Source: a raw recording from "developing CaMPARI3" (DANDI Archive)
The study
CaMPARI is a fluorescent calcium sensor that violet light converts permanently from green to red while calcium is high. Its fluorescence also dims reversibly on binding calcium. The authors expressed CaMPARI1 and candidate variants in mice with viral vectors and compared them by two-photon imaging of living visual cortex.

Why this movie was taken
It is one of many recordings made to compare variants. Mouse phpV8-3 (P60) expresses CaMPARI1 variant 8 from a PHP.N-capsid virus injected retro-orbitally. It was recorded during visual stimulation (type and timing not stored), at 950 nm, 135 µm deep by the recording's name. Left: fluorescence; a calcium rise darkens a cell. Right: same area, with dimming below each pixel's 85th percentile in the clip, in noise units, shown white. 150 frames, 0.4 s apart, 0–59.6 s; each averages 12 raw frames (30 Hz). The 172x172 px crop of a 512x512 field and the excerpt (raw frames 2274–4073 of 9640) were placed using the authors' traces, so are not random. Smoothed in time and space; contrast fixed; no motion or bleaching correction. Faint flickering mottle is noise; movement, bleaching, stray light or vessel shadows can also show. Scale not recorded; orientation uncertain. No violet illumination is stated for this clip.

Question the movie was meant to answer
Does this variant's fluorescence change in individual cells or surrounding tissue during the recording, and if so where, when and for how long?

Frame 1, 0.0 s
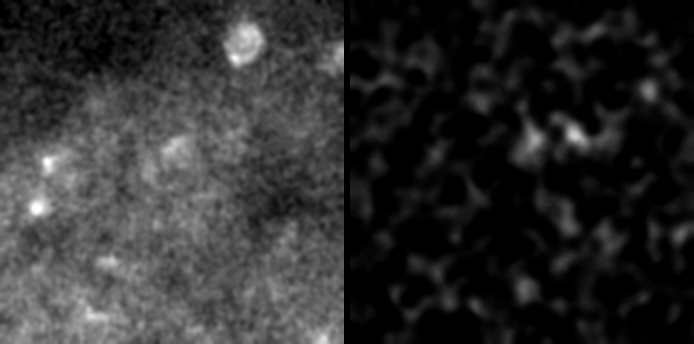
This is superficial visual cortex in a living mouse, probably near the layer 1–2/3 border at 135 µm. Neuronal cell bodies sit here in neuropil, a dense mesh of dendrites, axons and synapses, alongside glia and capillaries. When a neuron fires, voltage-gated channels admit calcium, with synaptic receptors adding more in dendrites; pumps and exchangers then clear it over hundreds of milliseconds to seconds. CaMPARI1 variant 8 binds that calcium through calmodulin and dims, recovering as calcium falls. Without violet light, none being stated, permanent photoconversion is not expected, so the movie probes this reversible dimming during visual stimulation.

Expression is uneven: one rounded cell carries a bright rim, as when a sensor fills cytoplasm around a nucleus, while smaller compact bright profiles could be processes or partly sectioned cells. Diffuse signal between them is probably neuropil, and the darker region beyond it may be poorly labelled tissue or a vessel's shadow.

The mid-field tissue already looks calcium-loaded as the clip opens. Dimming is strong at a fainter profile and at the elongated profile beside it, well above the mottle that is heavy everywhere in this noisier first frame, while the rimmed cell shows little. The two patches could be one active cell, two, or a shared pocket of neuropil; a single frame cannot say.

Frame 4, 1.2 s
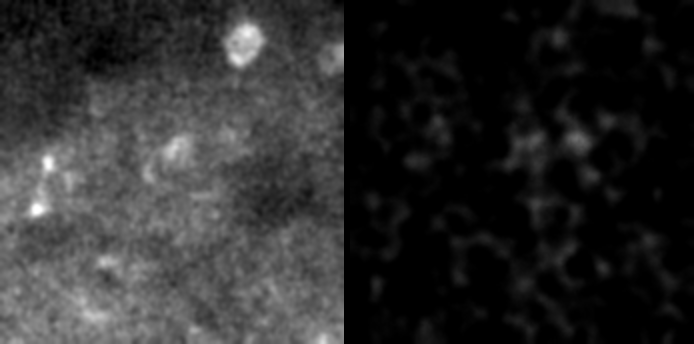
The mid-field tissue stays calcium-loaded, with no real sign yet of clearance. The fainter neighbour and the elongated profile remain dimmed by roughly a tenth of their brightness above the darkest tissue, and the zone containing both barely changes against its surroundings. Repeated spikes or synaptic input, balanced by extrusion, would suit a load that holds for more than a second.

The map looks calmer mainly because its mottle thins and the whole field brightens slightly, poorly labelled tissue included. A change shared so widely says little about calcium. The two compact bright profiles and the thin strand near them belong to the fixed structure of the tissue, probably processes or a capillary-associated cell. The rimmed cell stays bright with no sustained dimming, so it gives no sign of a calcium rise here.

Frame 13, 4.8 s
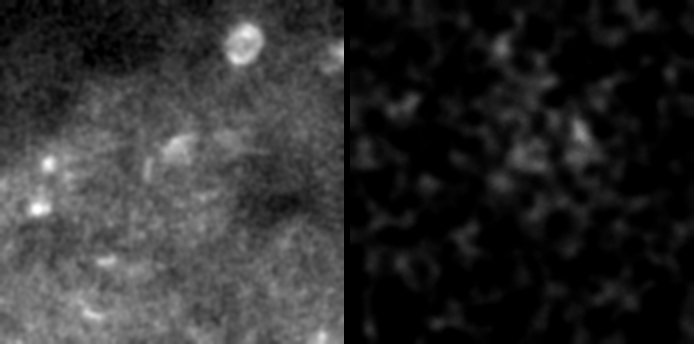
The mid-field tissue holds its calcium load, with one small further rise at the two profiles. The elongated profile dims most at about 3.2 s, along a curved band, and eases by 4.0 s; the neighbour deepens at about 3.6–4.0 s and then stays dimmed. A short extra burst of spikes or synaptic input on top of ongoing entry would suit this. The 0.4–0.8 s offset hints at two sources, but it is within the noise and the temporal smoothing, so it cannot establish an order.

Between and around the profiles the tissue stays dimmed throughout, which points to sustained entry rather than a single burst that recovers. Sideways movement is a poor rival, since the cells and processes hold their positions to a small fraction of a cell width. From about 4.4 s mottle spreads across the map as the whole field darkens a little, poorly labelled tissue included, so the scattered new spots are not convincing activity. The rimmed cell again shows no sustained dimming.

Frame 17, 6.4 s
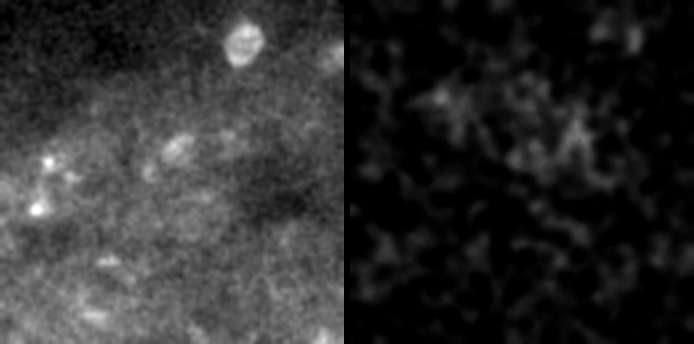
The mid-field tissue stays calcium-loaded at an almost constant level, as expected when repeated spikes or synaptic input admit calcium about as fast as pumps and exchangers remove it. Neither profile shows a clear new transient. Dimming over the elongated profile narrows toward one edge and then softens, while the neighbour's compact patch spreads into a fork by 6.4 s, but the zone as a whole barely changes.

These shifting shapes are mostly noise riding on a steady signal, so they should not be read as calcium moving between compartments. Movement explains the persistence poorly: the cells keep their positions, and the rimmed cell's changing centre, probably its nucleus, varies no more than noise would make it. The weak dimming at and beside that cell is poor evidence of calcium entry. Another faint patch at 6.0–6.4 s, near the poorly labelled tissue, forms while the whole field is slightly darker, so I would not call it neuropil activity.

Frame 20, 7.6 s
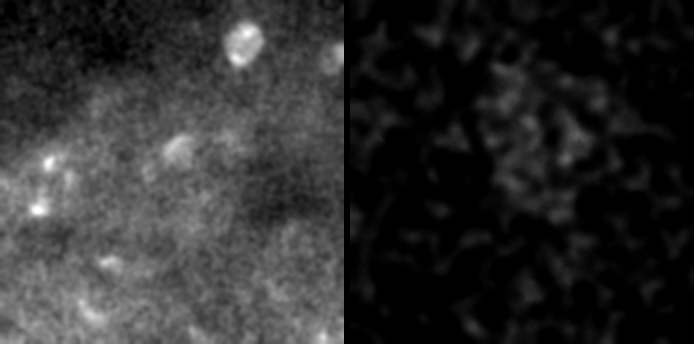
The calcium signal now looks less like two separate cells and more like activity shared with the neuropil around them. Dimming loses its peaks between 6.4 and 6.8 s, then by 7.2–7.6 s forms a patchy zone spanning both mid-field profiles and the tissue between and around them, where it is deepest so far. Many dendrites and axon terminals taking up calcium together could produce this, as could one out-of-focus active cell. A local change in blood absorption would also dim a whole patch. Each point barely exceeds the mottle, but taken together the zone is clearly darker than tissue elsewhere. The fainter neighbour still holds one of the stronger patches, its fork closing into a compact shape, so a local contribution there remains possible.

The patch near the poorly labelled tissue fades within about 0.4–0.8 s, so it gives no support for neuropil activity there. The rimmed cell's flanking dimming also fades while its body stays bright, again giving no evidence of a calcium rise.

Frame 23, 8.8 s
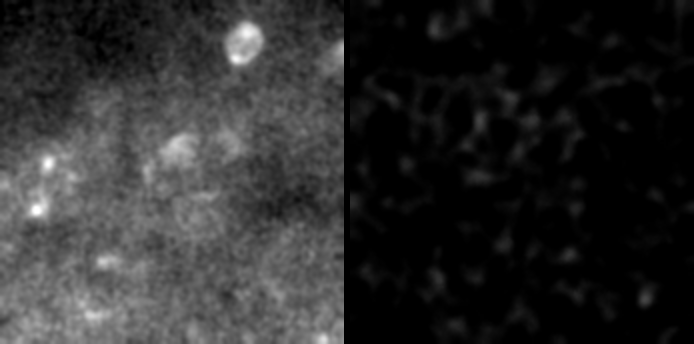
The mid-field tissue sheds about half of its calcium load, as expected if entry slackens and pumps and exchangers gain ground until some of the sensor lets go. The diffuse dimming breaks up first, between 8.0 and 8.4 s, and the fainter neighbour thins from a compact patch at 8.0 s to a weaker remnant by 8.8 s. That slight lag would suit a cell body or thick dendrite clearing calcium more slowly than fine processes, but it is too small against the noise to prove a local source.

The map exaggerates this recovery, because the whole field brightens over the same second, poorly labelled tissue included. Compared with its surroundings, the zone is still dimmed at 8.8 s, so this is a partial relief and not a return to the resting state. The rimmed cell shows no dimming, and the remaining scattered spots are no stronger than mottle.

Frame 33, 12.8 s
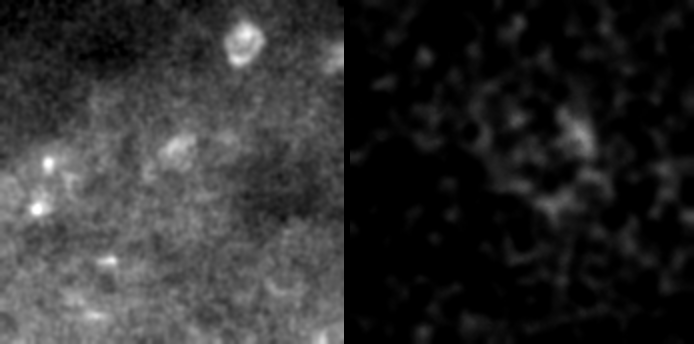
The mid-field tissue takes on calcium again, and the fainter neighbour then gives the most convincing local rise so far, probably from a burst of spikes or synaptic input to a cell body or thick dendrite. The partial relief ends quickly: by 10.0 s the zone around both profiles is as dimmed as before, and it stays so. On top of this the neighbour, only moderately dimmed at 10.8 s, darkens into a compact, elongated patch by 11.6 s, peaks near 12.0 s and is broader but still strongly dimmed at 12.8 s. Its fluorescence sinks toward the neuropil meanwhile, while the elongated profile beside it shows weaker dimming. A local source riding on shared activity would suit both features.

A compact spot at the faint rounded outline below darkens at 10.0 s and is weak by 10.8 s. It could be a weakly expressing cell taking up calcium briefly, though its size is close to what noise gives. Mottle rises at 12.8 s as the whole field darkens slightly. The rimmed cell stays bright, without sustained dimming.

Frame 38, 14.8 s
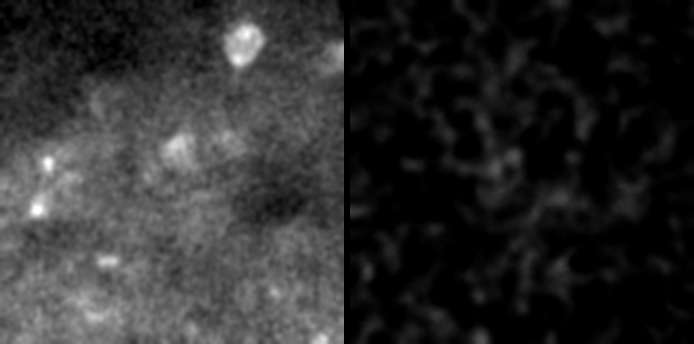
The mid-field tissue holds its calcium load for about another second, then clears most of it, ending a loaded period that has lasted since the clip began. The fainter neighbour's dimming tightens into a compact streak through 13.2–13.6 s, weakens at 14.4 s and is mostly gone by 14.8 s, when its body stands out from the neuropil again. Renewed spiking or synaptic input followed by extrusion would suit a fall within about 0.8 s after such a long plateau. Arcs around the elongated profile strengthen at 13.6 s and fade on the same schedule, so the surrounding neuropil probably shares the input, or one source underlies all of it.

This recovery is the clearest reversal so far, and it runs against the rest of the field, which stays slightly darkened. A field-wide brightness change therefore cannot explain it, and the cells keep their positions, so neither does sideways movement. A local change in blood absorption remains possible. The rimmed cell itself stays bright.

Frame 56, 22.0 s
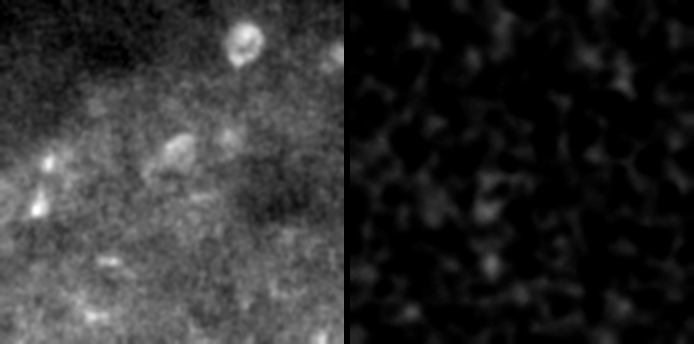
A small site at the elongated profile's far tip, on the side away from the fainter neighbour, probably takes up calcium in the sharpest event yet. Its dimming grows from 14.8 s, peaks at about 15.6–16.0 s with the loss of nearly a quarter of its brightness above the darkest tissue, is half recovered by 17.2 s and gone by 18.8 s. The spot is much smaller than the rimmed cell, so it could be a dendrite, a bouton cluster or the edge of a cell body. Calcium entry over about 1 s and extrusion over the next 2 s would fit. The fall is deeper and longer than noise gives at other sites of this size, and no other compact profile dims with it.

The neighbour does the opposite and finishes recovering: by about 17 s the mid-field zone has lost its last dimming and sits in its low-calcium state. Weak patches return across the map by 22.0 s as the whole field darkens, as it did from about 4 and 12 s. This rhythm of about 8 s changes poorly labelled tissue nearly as much as cells, so it is more likely stray light, perhaps from a stimulus screen, than calcium.

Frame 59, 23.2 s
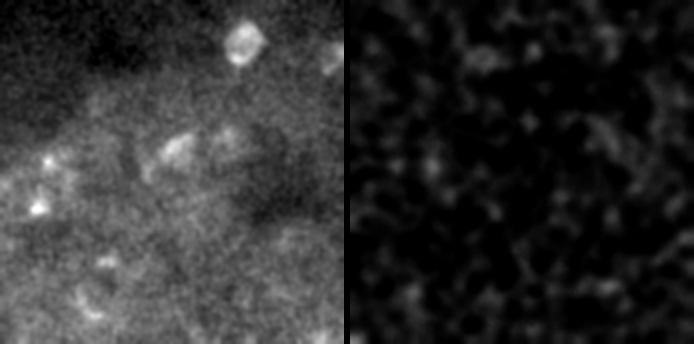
The mid-field tissue shows no convincing new calcium entry. The patches below the elongated profile merge into a loose column at 22.4 s, break up at 22.8 s and are mostly gone by 23.2 s. The profile's tail dims slightly with them, which could be a small calcium load in a process, but it barely exceeds the mottle.

Most of what brightens the map here is the dark half of the field-wide rhythm, deepest at about 23.2 s, which touches poorly labelled tissue as well as cells. The changing outlines of the small processes and of the rimmed cell's centre, probably its nucleus, are no larger than noise, so they indicate neither calcium entry nor a focal shift.

A faint band of dimming forms beside the fainter neighbour at 22.8–23.2 s, along the darker tissue. It appears during the same field-wide darkening and the neighbour itself stays bright, so it is not good evidence of activity.

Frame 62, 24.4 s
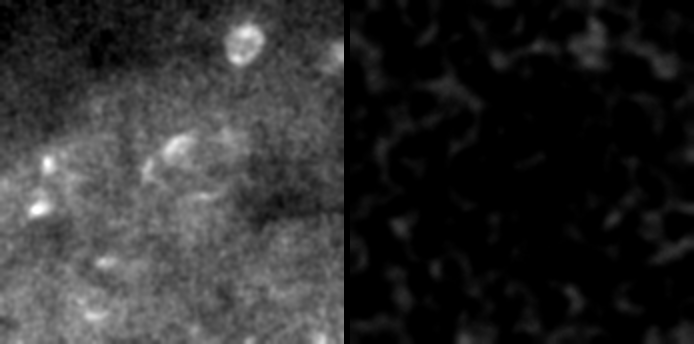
The mid-field tissue stays in its low-calcium state, with entry apparently minimal and the sensor mostly unbound. The last weak dimming thins through 24.0 s and is almost gone by 24.4 s across the elongated profile, its fainter neighbour and the neuropil between them, as the whole field also brightens. The band beside the neighbour fades at the same time, too brief and weak to count as calcium activity.

The rimmed cell dims slightly while the mid-field is quiet, by about 2% of its displayed level at 24.4 s, and unlike the mottle this does not lift as the field brightens. A small calcium rise in that cell is possible, but the change is only a little larger than its ordinary fluctuation. Its dark centre, probably the nucleus, looks clearer here, within the range that noise produces.

A thin streak below the zone looks sharper at 24.0–24.4 s. It belongs to the standing structure of the tissue, probably a process or the upper edge of a weakly labelled cell, and does not link the two profiles into one cell.

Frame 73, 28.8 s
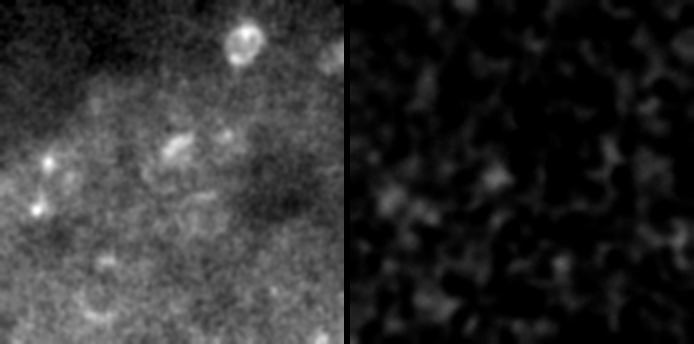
The mid-field tissue stays in its low-calcium state through almost the whole interval, with no sustained dimming while the elongated profile and its neighbour remain visible. Calcium entry is probably at or below what extrusion can match, or too small for this sensor to report. The rimmed cell's slight dimming is gone by about 27 s, leaving at most a weak, brief candidate there.

At 28.4–28.8 s the elongated profile's tail fades under a compact spot of dimming, at the site that dimmed at 16.0 s. A second calcium entry in one process would fit, and the return to the same small place favours it. Mottle rises across the whole field at the same moment, as the next dark phase of the field-wide rhythm begins at about 28 s, and the lower compact profile dims a little with it. The tail dims more than these neighbours, so the general change explains only part of it. Dimming beside the neighbour at 28.0 s lies on the darker tissue's border and weakens by 28.8 s.

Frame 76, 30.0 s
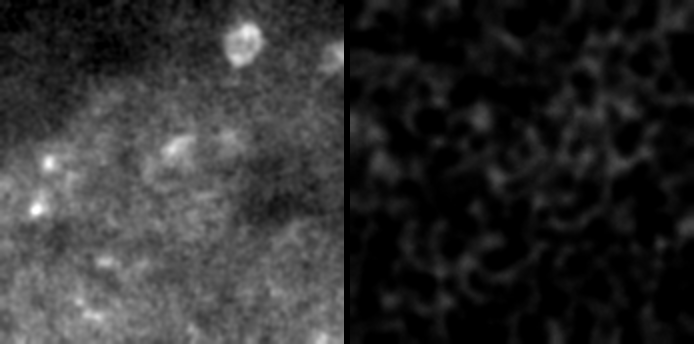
The process at the elongated profile's tail probably takes up calcium and starts to clear it, just as the mid-field zone begins to load again. The tail's compact dimming is strongest at 29.2–29.6 s and has eased by about a third at 30.0 s, still visible. Spikes or synaptic input followed by extrusion and sensor unbinding would suit an event of about 2 s, close in place and pace to the one at 16.0 s but only half as deep, so noise cannot be fully excluded. The patch at the lower compact profile fades sooner.

Between 29.6 and 30.0 s a net-like dimming spreads around the fainter neighbour and the elongated profile. It has no compact centre yet, but the zone darkens against its surroundings well beyond its earlier fluctuation, while the field-wide darkening affects the rest evenly. A shared calcium rise in cells and neuropil is the likelier reading. The rimmed cell does not join in.

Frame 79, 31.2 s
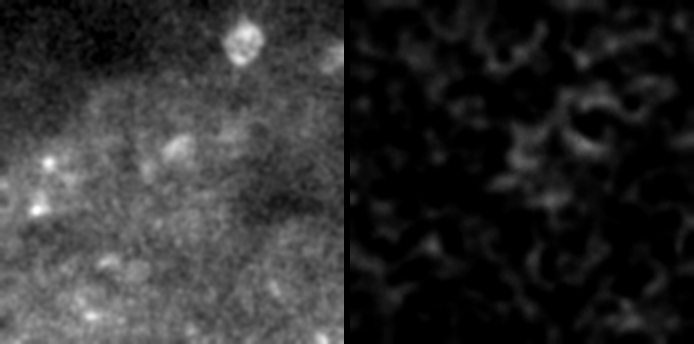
The mid-field tissue is taking on calcium again, after more than ten seconds near its low-calcium state. The net-like dimming gathers from 30.0 s and by 30.8–31.2 s forms an open ring at the fainter neighbour, with a second patch along the elongated profile's flank and weaker ones beyond its tail and near the rounded body. The zone as a whole reaches a steady level by about 30.4 s, within roughly a second of its first darkening. Shared input to cells and neuropil would suit this joint build-up, as would one source lying partly out of focus.

The neighbour fades toward the neuropil, with dimming around a spared core instead of one compact patch. Calcium in cytoplasm around a sensor-poor nucleus is a possible reading, but noise on a diffuse signal could leave such a gap. The rimmed cell shows no sustained dimming, and its changing centre is within noise. The cells keep their positions, so sideways movement is unlikely to produce the dimming. Clearance has not yet begun.

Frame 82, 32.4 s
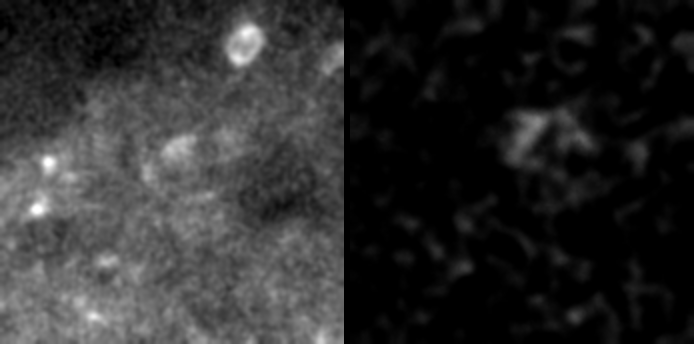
The calcium rise in the mid-field tissue deepens, most visibly at the elongated profile. Dimming along that profile's flank stays diffuse at 31.6 s, gathers at 32.0 s and becomes a compact band by 32.4 s, while its fluorescence sinks toward the neuropil. The neighbour does not let go as this happens: its dimming narrows to a smaller patch but strengthens again by 32.4 s. Spiking or synaptic input that outpaces extrusion in both places, or in one source spanning them, would suit this build-up over about 0.8 s, as mottle falls elsewhere.

The zone is now as dark against its surroundings as it was during the first loaded period, at much the same place and extent. That repeat favours a fixed source in the tissue over chance noise. The neighbour's ring loses its outer arc by 32.0 s, so the reading of calcium in cytoplasm around a nucleus gains no support. The rimmed cell shows only a faint arc of dimming at its edge.

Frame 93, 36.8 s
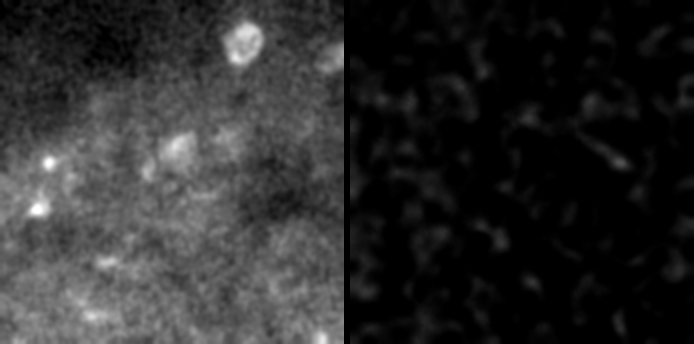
The mid-field tissue completes its second long calcium episode, about 7 s from the build-up at 29.6 s, shorter than the loaded period that opened the clip. The zone stays steadily dimmed until about 35.2 s, then recovers mostly within 1.5 s. The elongated profile's dimming shrinks from 33.2 s and breaks up through 34–35 s. The fainter neighbour instead dims again, forming a partial ring at 34.0 s and a stronger crescent at 34.4–34.8 s, then fragments and is mostly clear by 36.8 s. Renewed spikes or synaptic input to the neighbour, followed by extrusion, would suit this order and hint at two partly independent sources, though the difference is only slightly above noise.

The ring around a spared core, about as wide as the rimmed cell, keeps open the reading of cytoplasm around a nucleus. As the zone recovers, the rest of the field enters another dark phase, so the recovery is local and not a general brightening. The rimmed cell stays bright. The thin streak of dimming at 36.8 s, beside the darker tissue, could be a process or noise.

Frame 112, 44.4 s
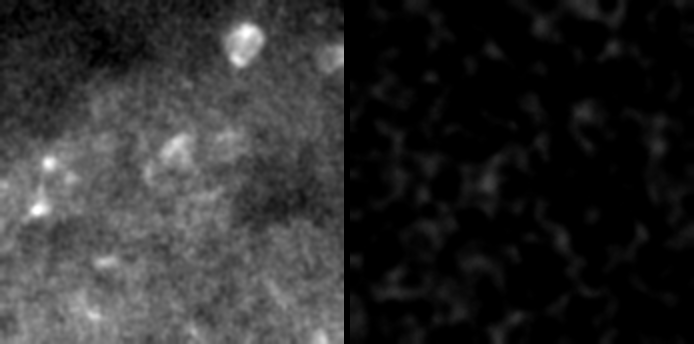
The mid-field tissue settles close to its low-calcium state, though slightly dimmer than before the last episode, so a small calcium entry may continue or the bright baseline may have shifted a little. Both profiles and the tissue between them dim again briefly and shallowly at about 39.6–40.8 s, a weak candidate for another rise.

The tail gives the more local signal. A patch below it at 38.0 s becomes a column reaching it at 39.2 s, and the tail itself is darkest at 39.6–40.0 s, clearing by about 41 s. It dims again to a compact spot at 43.6 s and is recovering by 44.4 s. Both dips are about as deep as the one at 29.2 s. Repeated brief entry into one process would fit, but noise reaches this depth at a few other sites. An isolated patch lower down at 42.0 s is gone by 43.2 s.

Mottle at 37–39 s follows the dark phase of the field-wide rhythm. The rimmed cell stays bright.

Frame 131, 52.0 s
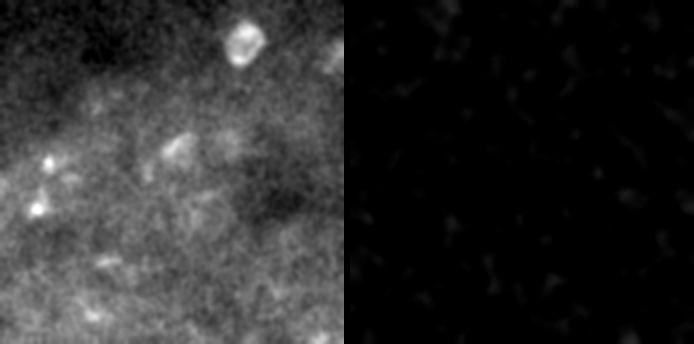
The mid-field tissue remains near its low-calcium state, with no convincing local calcium rise. Weak dimming spreads across the field at 45.6–46.8 s, including poorly labelled tissue, then thins and nearly disappears by 50.8–52.0 s. This is another turn of the field-wide rhythm, darker from about 44 to 48 s and brighter from about 48 to 52 s, so it is poor evidence of shared synaptic input. The elongated profile and fainter neighbour stay visible without a stronger patch of their own, and both have probably kept calcium entry within what extrusion can clear. The zone around them stays only slightly dimmer than in the earlier quiet period.

The tail is quieter than before. A small spot just beyond it at 48.0 s, gone by 49.6 s, barely exceeds the mottle, so it is weak evidence of another entry there. The rimmed cell's edge dims faintly at 49.6 s as its probable nucleus becomes clearer, a change within noise, and its brightness shows no sustained fall.

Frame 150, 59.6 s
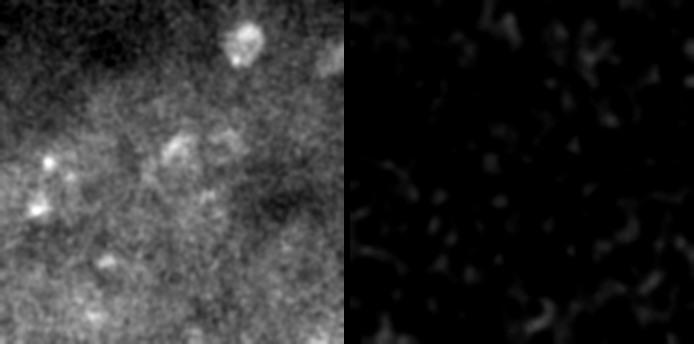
The mid-field tissue ends the clip near its low-calcium state, with no convincing new rise. From 53.2 to 56.0 s weak dimming spreads across cells, neuropil and poorly labelled tissue alike, then thins, as in earlier dark phases of the field-wide rhythm. The zone around the two profiles dims a little more than its surroundings at about 54–55 s and 57–58 s, when two small patches flank the fainter neighbour, and at 58.4 s a faint ring touches the elongated profile. These are possible small calcium entries, but too weak to claim, and the patches are gone by 59.6 s.

The rimmed cell dims by a percent or two of its displayed level over the last second or so, within its usual fluctuation, and has shown no large or lasting dimming throughout.

Across the minute, the best candidates are the two long mid-field loads, from the start to about 14 s and from about 30 to 36 s, and the brief, sharp dip at the tail near 16 s. All are small and local. Sideways movement explains them poorly, but a local change in blood absorption is not excluded for the mid-field zone.

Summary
In superficial visual cortex, spikes and synaptic input admit calcium into neurons, and pumps and exchangers remove it. CaMPARI1 variant 8 dims while bound to calcium and recovers as calcium falls. Most tissue stayed near its bright, low-calcium state.

Probable activity centred on one mid-field zone, about two cell bodies wide with a fainter halo, containing an elongated profile and a fainter neighbour. The zone was dimmed from the start to about 14 s, with only partial relief near 8.8 s and a local peak at the neighbour near 12.0 s. It recovered from 14.4 s, stayed bright from about 17 to 29 s, dimmed again from 29.6 s to about 36.5 s, and then sat slightly below its brightest level. The elongated profile's tail dimmed sharply at 15.6–16.0 s and less convincingly at about 29, 40 and 43.6 s. The rimmed cell never dimmed strongly or for long.

The whole field, poorly labelled tissue included, also darkened and brightened slightly about every 8 s. The change was almost equal in dim and bright tissue, so stray light is likelier than calcium.

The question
Yes, probably, but weakly. Fluorescence dips reversibly in the mid-field zone for at least 14 s and then for about 7 s, by roughly a tenth of its brightness above the darkest tissue, and for about 2 s at the tail near 16 s. Frames at 3.2, 12.0, 16.0, 32.4 and 34.4 s show these best; 18.4, 25.2 and 52.0 s show quiet tissue. The rimmed cell gives no convincing response.

Cells held their positions, so sideways movement explains these dips poorly. Local blood absorption, or a very local depth shift, is not excluded. An 8 s rhythm would fit 4 s gratings alternating with 4 s of grey, a protocol used with CaMPARI elsewhere [PMC9871923], but the long dips do not repeat with it and none can be called visually evoked. The selected excerpt cannot show how common such events are.

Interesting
1. The same zone loaded twice, with similar place and depth. It could be neurons and neuropil sharing input, one out-of-focus cell, or, if astrocytes carry the sensor, a glial domain responding over seconds. Confidence is moderate that the dimming is real and local, low for its source; the two profiles' differing order is barely above noise. A z-stack, a calcium-insensitive marker and a vessel label could separate these.

2. The tail dimmed while the neighbour recovered. This could be calcium confined to a dendrite, or part of a cell body cut by the focal plane. Confidence is moderate for the event at 16 s, low for the later ones. Faster imaging at higher magnification, with a calcium-insensitive marker, would test it.

3. The brightest cell, with its probable sensor-poor nucleus, stayed unresponsive. It may have been silent, unresponsive to this stimulus, or buffered by abundant sensor. Confidence is moderate for the lack of strong dimming, low for its cause. Varied stimuli and targeted electrical recording, compared with expression across cells, could distinguish these.

